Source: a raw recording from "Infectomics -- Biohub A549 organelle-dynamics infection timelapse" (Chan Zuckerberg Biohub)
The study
A collection of live timelapses of A549 human lung adenocarcinoma cells carrying fluorescent reporters, imaged in 3D on Mantis, a combined label-free and light-sheet microscope, uninfected or infected with a flavivirus. With this marker the archive holds 45 Zika fields (five wells) and 9 uninfected fields (one well).

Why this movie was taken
It is one of the Zika fields (MOI 5, well B4), not chosen for what it shows. Left: light-sheet fluorescence, green = SEC61B (endoplasmic reticulum), magenta = pAL17 (viral infection reporter). From general knowledge, not the record, such sensors are anchored in the endoplasmic reticulum and move into the nucleus once cut by the viral protease. Right: label-free phase of the same field, one plane. 57 frames, 30 min apart, from 5 h to 33 h after infection (taking the archive's 'hours post perturbation' as the first frame); 0.260 µm per pixel. Nine frames are empty in the archive and shown black. Fluorescence is a projection that may not span the whole cell depth, shown with gamma 0.7 and fixed contrast; the brightest parts can saturate. No bleaching, drift or focus correction. Fields of one well can overlap.

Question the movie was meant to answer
Do the endoplasmic reticulum, the reporter's location and brightness, and cell shape or number change over these hours in Zika-exposed cells, and if so when and in which cells?

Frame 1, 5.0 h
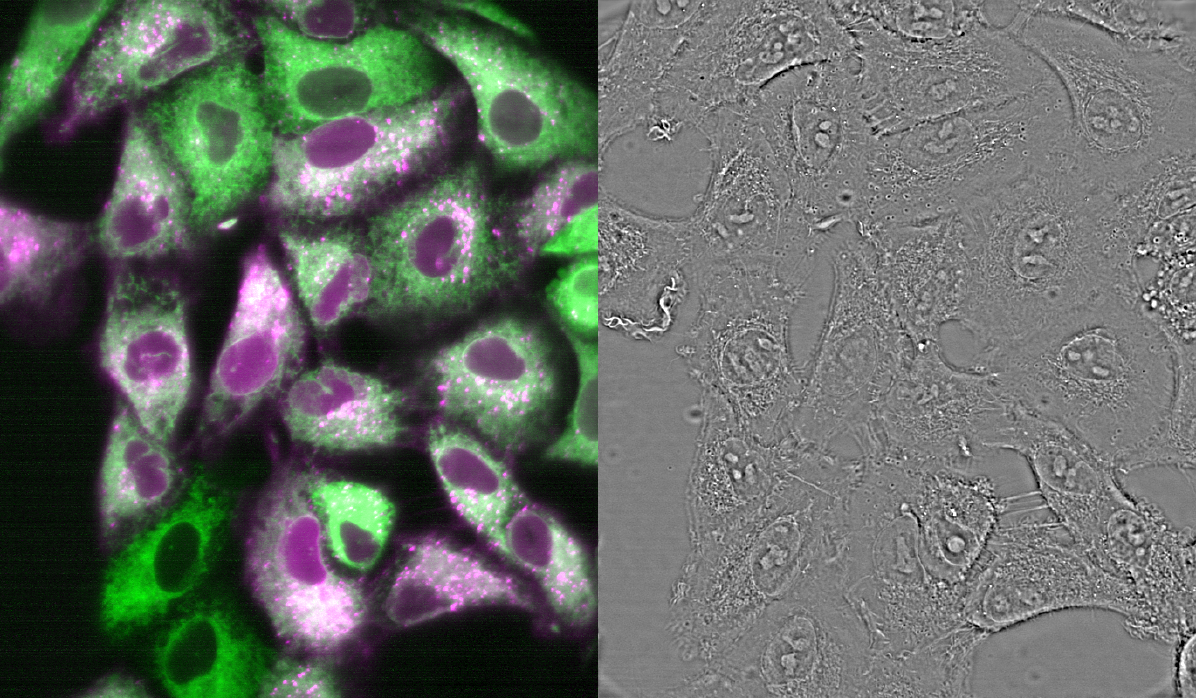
These A549 lung cells are the kind of epithelial host in which Zika must turn the endoplasmic reticulum into its factory. In work on other cells, the viral RNA is translated at ER-bound ribosomes, the NS2B-NS3 protease cuts the polyprotein at the ER's cytosolic face, and replication compartments form by invagination of the ER membrane. SEC61B, part of the translocon, shows that membrane here, while pAL17 probably sits on it until the protease frees a fragment to enter the nucleus. The movie therefore asks when each cell acquires protease activity and whether its ER is reorganised.

At 5 h the ER looks ordinary: SEC61B is dense around nuclei, opens into a fine network at thin cell edges, and outlines the nuclear envelope, including deep folds in several lobed nuclei. The cells are spread and attached, with distinct nucleoli in phase and no widespread rounding.

pAL17 varies strongly between cells. Many already carry it in the nucleus, as well as in the ER and in bright puncta, possibly lysosomes or aggregates; a few SEC61B-positive cells have almost none and may be unable to report infection. Because little viral protease is expected this early, the nuclear signal is probably largely baseline leakage, so a later rise within the same cell will be more telling than its presence now.

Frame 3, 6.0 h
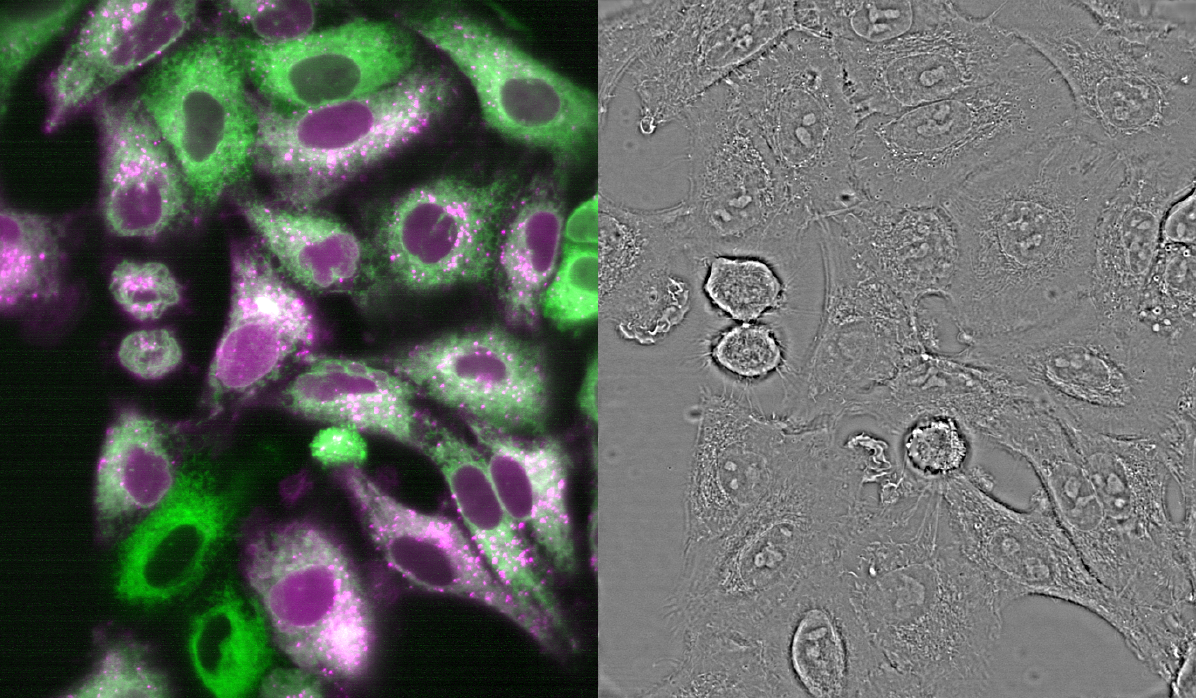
The cell cycle is still running in this Zika-exposed culture. One spread cell with pAL17 in its nucleus contracts at 5.5 h, when its reporter no longer fills a bounded nucleus, and by 6 h two similar round daughters lie side by side. Mitosis explains this better than viral damage: envelope breakdown mixes nuclear reporter with the cytoplasm, while SEC61B-marked ER is partitioned around the chromosomes. Nuclear pAL17 in these daughters will therefore need careful reading, since released protein can be re-imported as envelopes reform without new protease cleavage.

The compact, SEC61B-rich cell lying against a larger neighbour also rounds up between 5.5 and 6 h, leaving retraction fibres and showing no clear nucleus. It could be entering mitosis or detaching to die; whether it divides or respreads should decide.

Elsewhere the ER stays reticular and perinuclear, and nuclear pAL17 shows no consistent rise, which fits baseline leakage.

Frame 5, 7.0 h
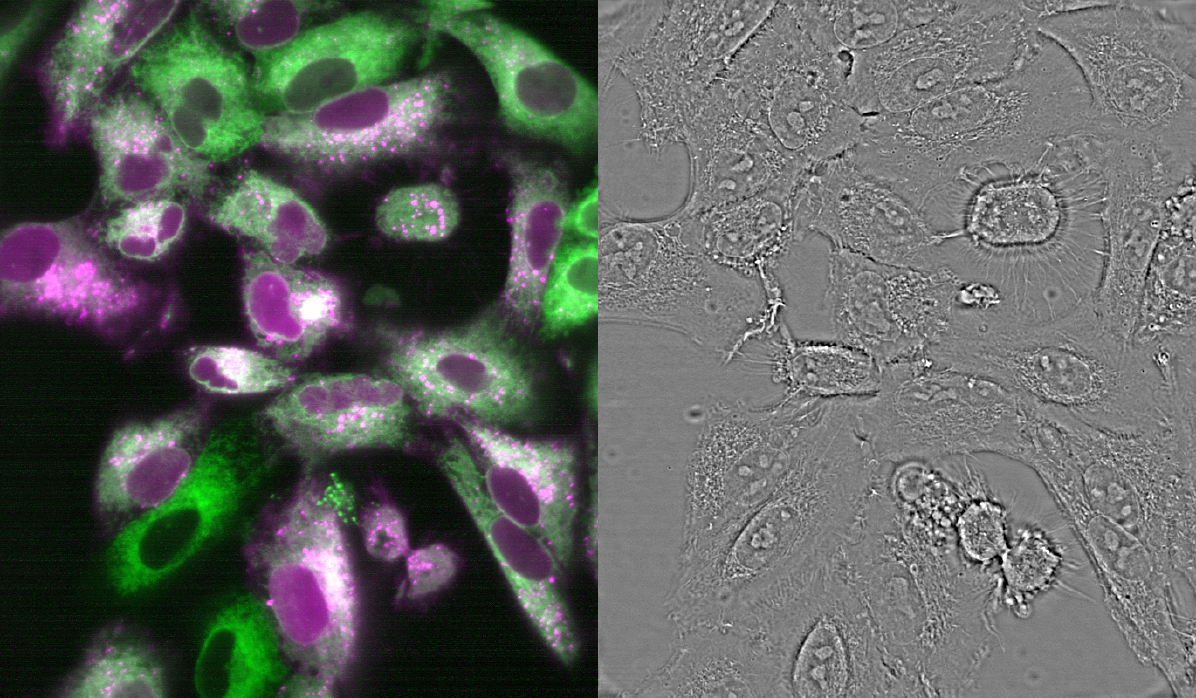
Division and death now separate. The two daughters have rebuilt nuclei and begun to respread: by 6.5 h pAL17 already fills small, lobed nuclei rimmed by SEC61B-marked envelope. Such rapid recovery fits re-import of protein released before mitosis, so it is not evidence of new cleavage. A neighbouring spread cell rounds at 6.5 h and is two small, similar bodies by 7 h, most likely another division. The cell with the deeply folded nucleus has rounded on retraction fibres and lost its nuclear pAL17, consistent with envelope breakdown.

The compact SEC61B-rich cell did not divide: it blebs, and its ER signal breaks into scattered beads, which looks like apoptosis. One early death cannot be assigned to Zika.

In one interphase cell, a compact mass bright in both markers persists as the nucleus indents around it and the cell contracts. This could be early viral ER remodelling, but aggregated reporter or pericentrosomal ER crowding is equally possible, since the mass was present earlier.

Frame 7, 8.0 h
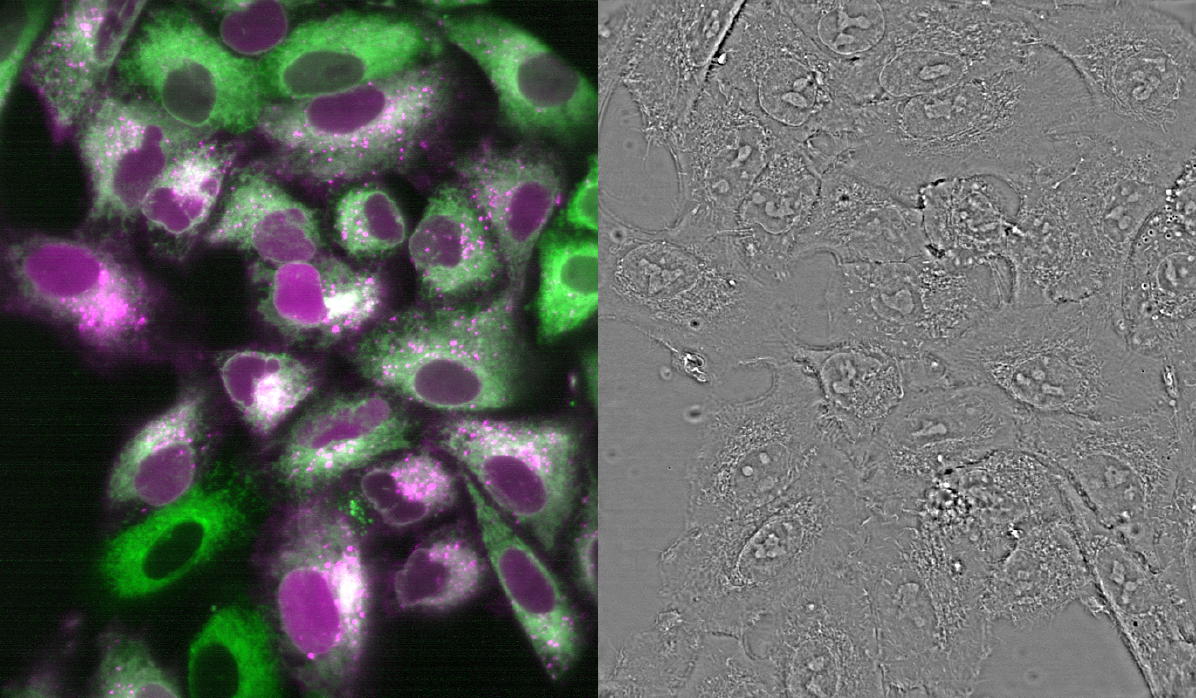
The cell that rounded with a folded nucleus has completed mitosis, confirming the envelope-breakdown reading. By 7.5 h two daughters sit side by side with pAL17 already back inside SEC61B-rimmed nuclei, and by 8 h both are flattening. The later-dividing pair below follows the same course, losing its rounded form and rebuilding lobed nuclei by 7.5 h. Re-import as envelopes reseal explains this speed without new protease cleavage.

In the spreading lower daughters, pAL17 puncta gather in the nuclear concavity, and one daughter of the first division holds a dense mass of both markers there. Such crowding probably reflects organelles collecting around the centrosome, so it weakens the viral reading of the similar mass in the interphase cell. That mass is now looser.

A first release of reporter may be starting. The compact nucleus beside that mass brightens by about a fifth between 7 and 8 h, and an unreshaped oval nucleus at the culture's edge by about a quarter, both without division. Reshaping could concentrate protein in the first but not the second; a sustained rise would decide. Most other cells keep reticular ER and show no clear nuclear rise. The apoptotic cell remains as granular debris with a few SEC61B beads.

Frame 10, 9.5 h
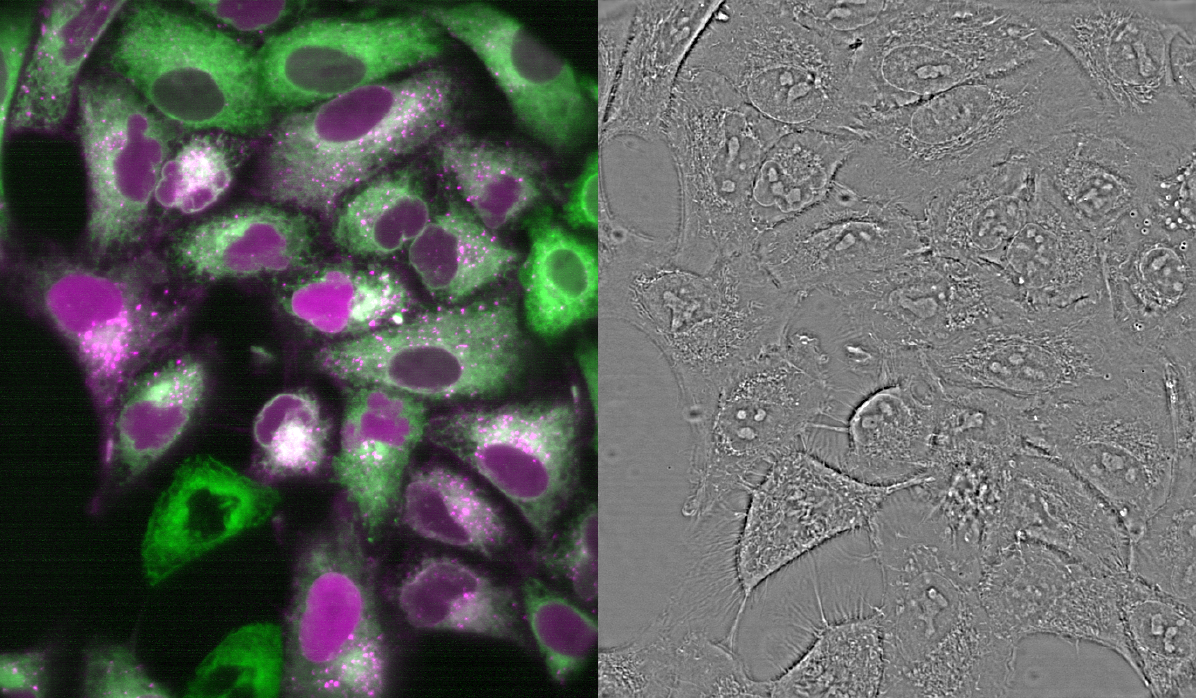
PAL17 now enters nuclei of cells that are not dividing, so viral protease is probably becoming active. In the cell with the compact bright nucleus, nuclear reporter rises by nearly a third between 8.5 and 9.5 h while its surrounding cytoplasm dims and its two-marker mass loosens into puncta. Nuclei of the edge cell and of a neighbour beside it rise by about a fifth, with closed envelopes. Nuclei in uninfected wells of this experiment only dim over these hours. A comparable sensor in dengue-infected cells begins to move at about 8 h (PMC9640912), so the timing fits.

A wave of contraction begins too. The SEC61B-rich, pAL17-negative cell has a smooth oval nucleus at 8.5 h; by 9.5 h its ER encloses an irregular dark area, nucleoli are no longer clear in phase, and it has shrunk onto retraction fibres. Mitotic entry is likely, but division must confirm it. Another reporter-poor cell below also pulls in its edges.

The lower daughter of the first division, its crescent nucleus wrapped around a dense two-marker mass, has rounded with an intact envelope. Born only at 6 h, it is unlikely to be in prophase; contraction, stress or centrosomal organelle crowding fits better. The daughters of the lower division have spread with no clear pAL17 rise, supporting re-import. The apoptotic cell's SEC61B beads have largely gone.

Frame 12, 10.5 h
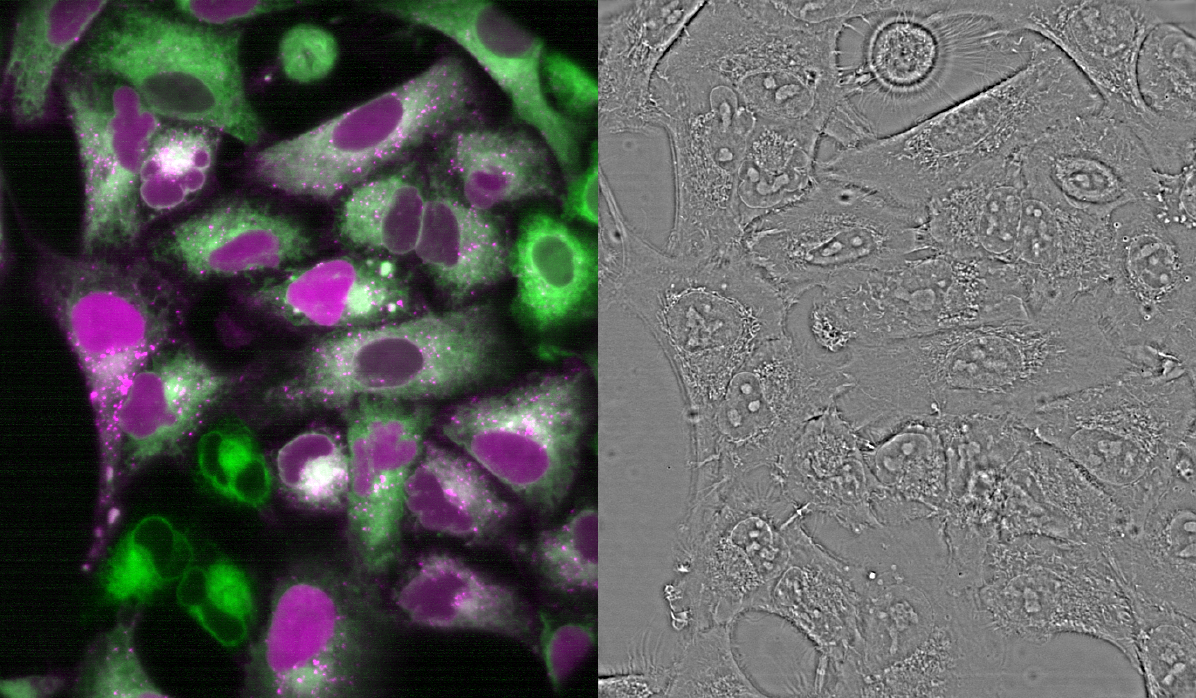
Reporter release spreads among interphase cells while the contraction wave resolves into mitosis. The edge cell's nucleus gains almost 40% more pAL17 between 9.5 and 10.5 h, and two lobed interphase nuclei near it gain a fifth or more, all inside closed SEC61B-rimmed envelopes. Uninfected nuclei fade instead, so protease cleavage explains this better than leakage.

The reporter-poor cell whose nucleus had lost its outline becomes two daughters by 10 h, confirming envelope breakdown. Its lower neighbour probably divides too, with one daughter moving fully into view. By 10.5 h SEC61B-marked envelopes enclose folded or lobed nuclei around dense ER. A centrosome-centred organelle cluster probably shapes this, so such a mass needs neither visible pAL17 nor viral remodelling, although these cells' infection status is unknown.

Another reporter-poor cell blurs its nuclear outline and nucleoli at 10 h, then rounds on radiating retraction fibres by 10.5 h. A band excluding SEC61B across it suggests chromosomes at metaphase.

The crescent-nucleus daughter keeps its envelope and two-marker mass for another hour. Its bright-nucleus neighbour holds its higher nuclear pAL17, and its mass is again compact: a SEC61B-rich body with large bright globules beside it, perhaps aggregates, ER whorls or early viral membrane.

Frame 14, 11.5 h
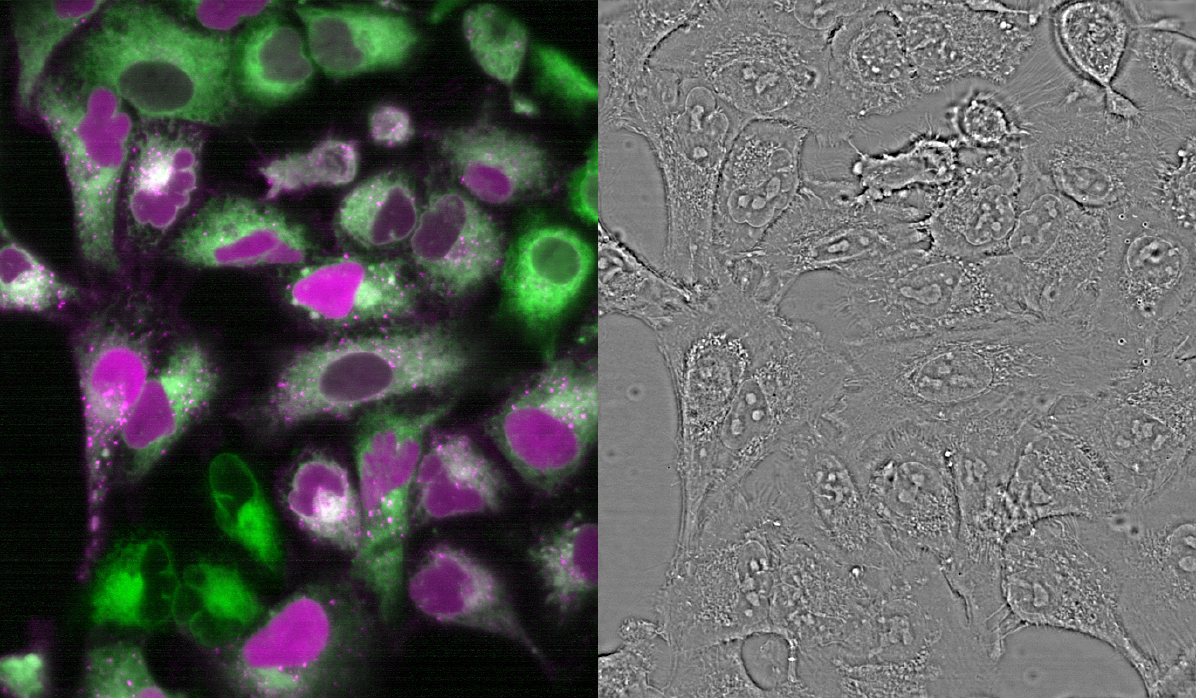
The culture keeps dividing, and mitosis produces the most abrupt reporter change, over a slower release in interphase cells. The reporter-poor cell with the SEC61B-excluding band is two cells by 11 h and two nucleated, flattened daughters by 11.5 h, confirming metaphase. A long, reporter-positive cell loses its nuclear pAL17 at 11 h: reporter spreads through the cell around irregular dark patches, probably condensed chromosomes, before it has fully rounded. By 11.5 h two contracted bodies lie on retraction fibres. Division is likely, but their unequal shapes leave damage possible until nuclei re-form. A reporter-poor cell nearby contracts and loses its nuclear outline, perhaps entering mitosis next.

Daughters from the 10 h division are opening up; one elongates as its nucleus swells into an oval, keeping a SEC61B-lined fold as a remnant of lobing.

The crescent-nucleus daughter's mass shrinks and its ER extends outward, so crowding looks reversible. Its bright-nucleus neighbour keeps the dense ER body while the large globules diminish, and its nuclear pAL17 climbs about a tenth further as the cytoplasm dims. One of the lower daughters born at 7 h, whose nucleus stayed level until 10 h, also begins to brighten. A delay of some hours after re-import argues for fresh protease cleavage there.

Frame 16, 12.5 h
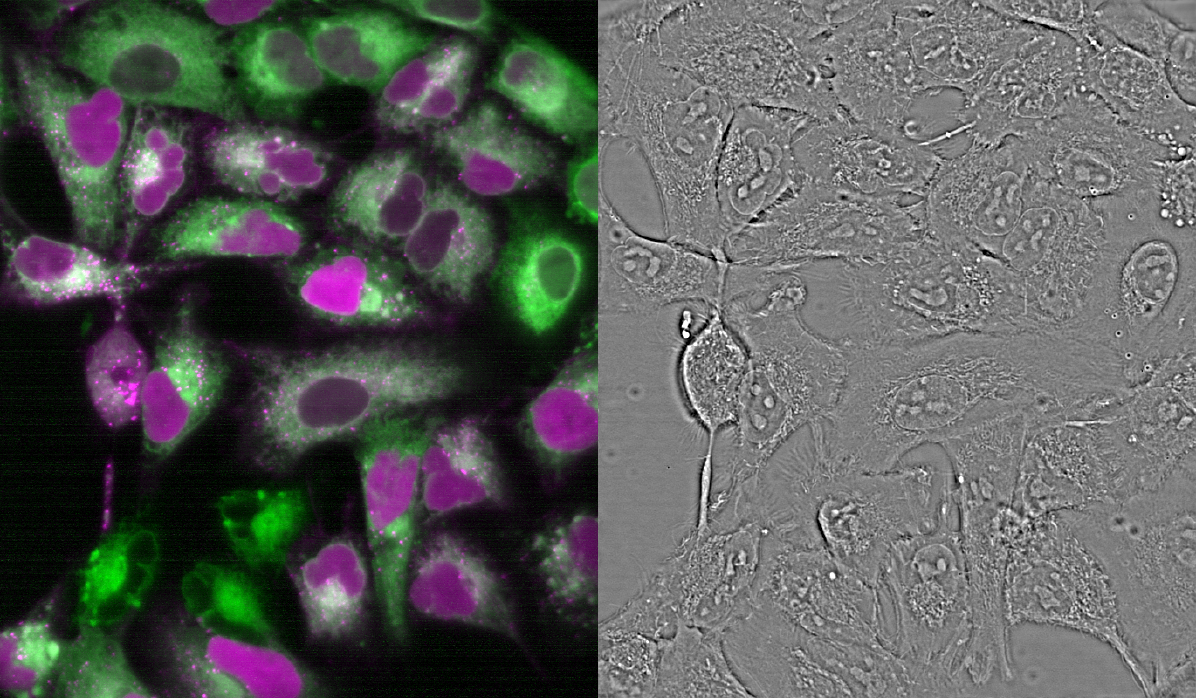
Division explains the abrupt changes, while interphase nuclei keep accumulating released pAL17. The unequal reporter-positive bodies are nucleated daughters by 12 h and flatten with lobed, pAL17-filled nuclei by 12.5 h, so they came from mitosis, not damage. The contracted reporter-poor cell also splits in two at 12 h.

A long reporter-positive cell loses its strong nuclear pAL17 at 12 h: reporter floods the cytoplasm, reaching its thin edges, while the cell is still spread. By 12.5 h it has rounded on retraction fibres without a bounded nucleus. Envelope opening before rounding fits mitotic entry, although division must confirm it; its puncta remain separate, so that pool is not freely soluble.

A newer change is in the ER of the reporter-poor daughters from 10 h. Dense SEC61B beads form at one cell's margin at 12 h, then multiply and appear in its neighbour, whose nucleus becomes angular as it contracts. Stress, membrane-protein aggregation or viral remodelling could explain this; without reporter, infection is untestable.

The brightest pAL17 nucleus levels off as its cytoplasm goes on dimming, but at least two other interphase nuclei rise by a tenth to a fifth over the hour, which supports continuing cleavage.

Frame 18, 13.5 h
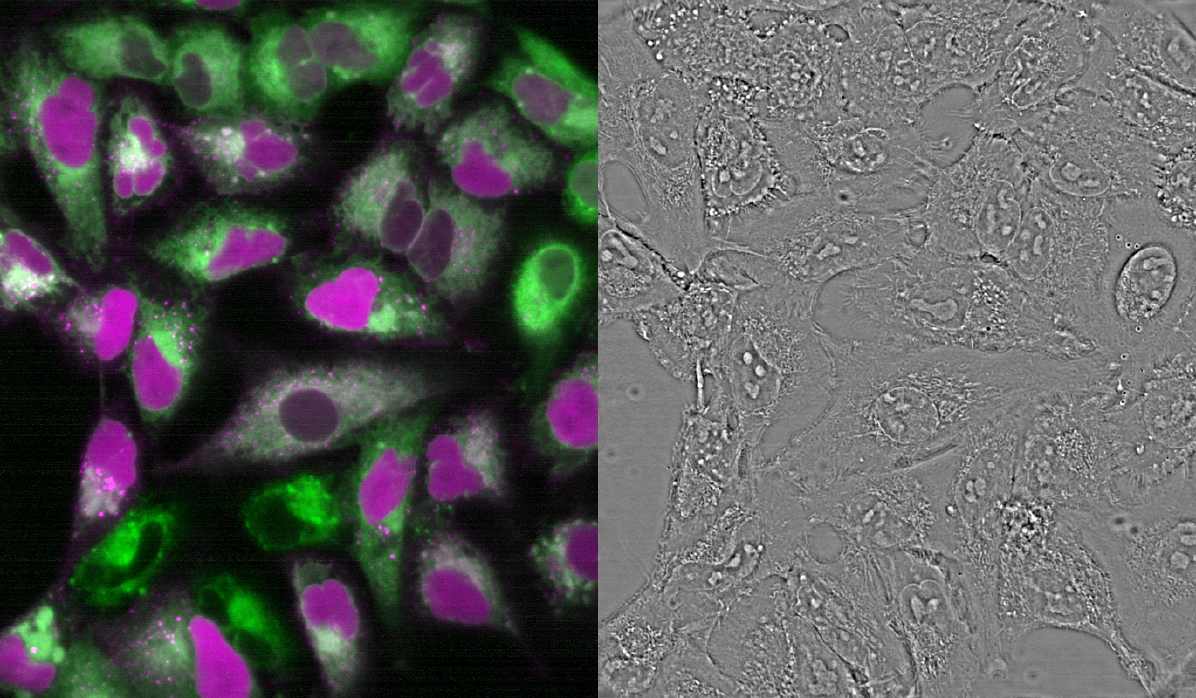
By now the typical reporter-positive nucleus holds slightly more pAL17 than its cytoplasm, a median ratio of about 1.2 at 13 h against about 0.7 at 5 h and in uninfected fields. Protease release has therefore become widespread; two traced interphase nuclei gain another 15 to 30% over this hour without dividing.

Division still gives the abrupt shifts. The long cell that flooded its cytoplasm with pAL17 has two nucleated daughters by 13 h, confirming mitosis, and by 13.5 h they flatten while a thin strand, probably an intercellular bridge, still joins them. Their nuclei brighten over that last half hour as diffuse cytoplasmic pAL17 fades, whereas puncta persist. Soluble reporter is probably still being imported after the envelopes close, so in new daughters a rise can occur without new cleavage. A reporter-poor cell rounds on retraction fibres at 13 h and is two nucleated cells by 13.5 h.

The beaded ER in the 10 h daughters changes within the hour: beads become sparser and the angular nucleus opens into an oval. Transient postmitotic reshaping and early ER clustering both remain possible; in other Zika-infected cells ER clusters grow, merge and move toward the nucleus (PMC10754076). Another reporter-positive cell shows large SEC61B globules beside its nucleus. The brightest pAL17 nucleus stays steady as its adjacent ER mass loosens again.

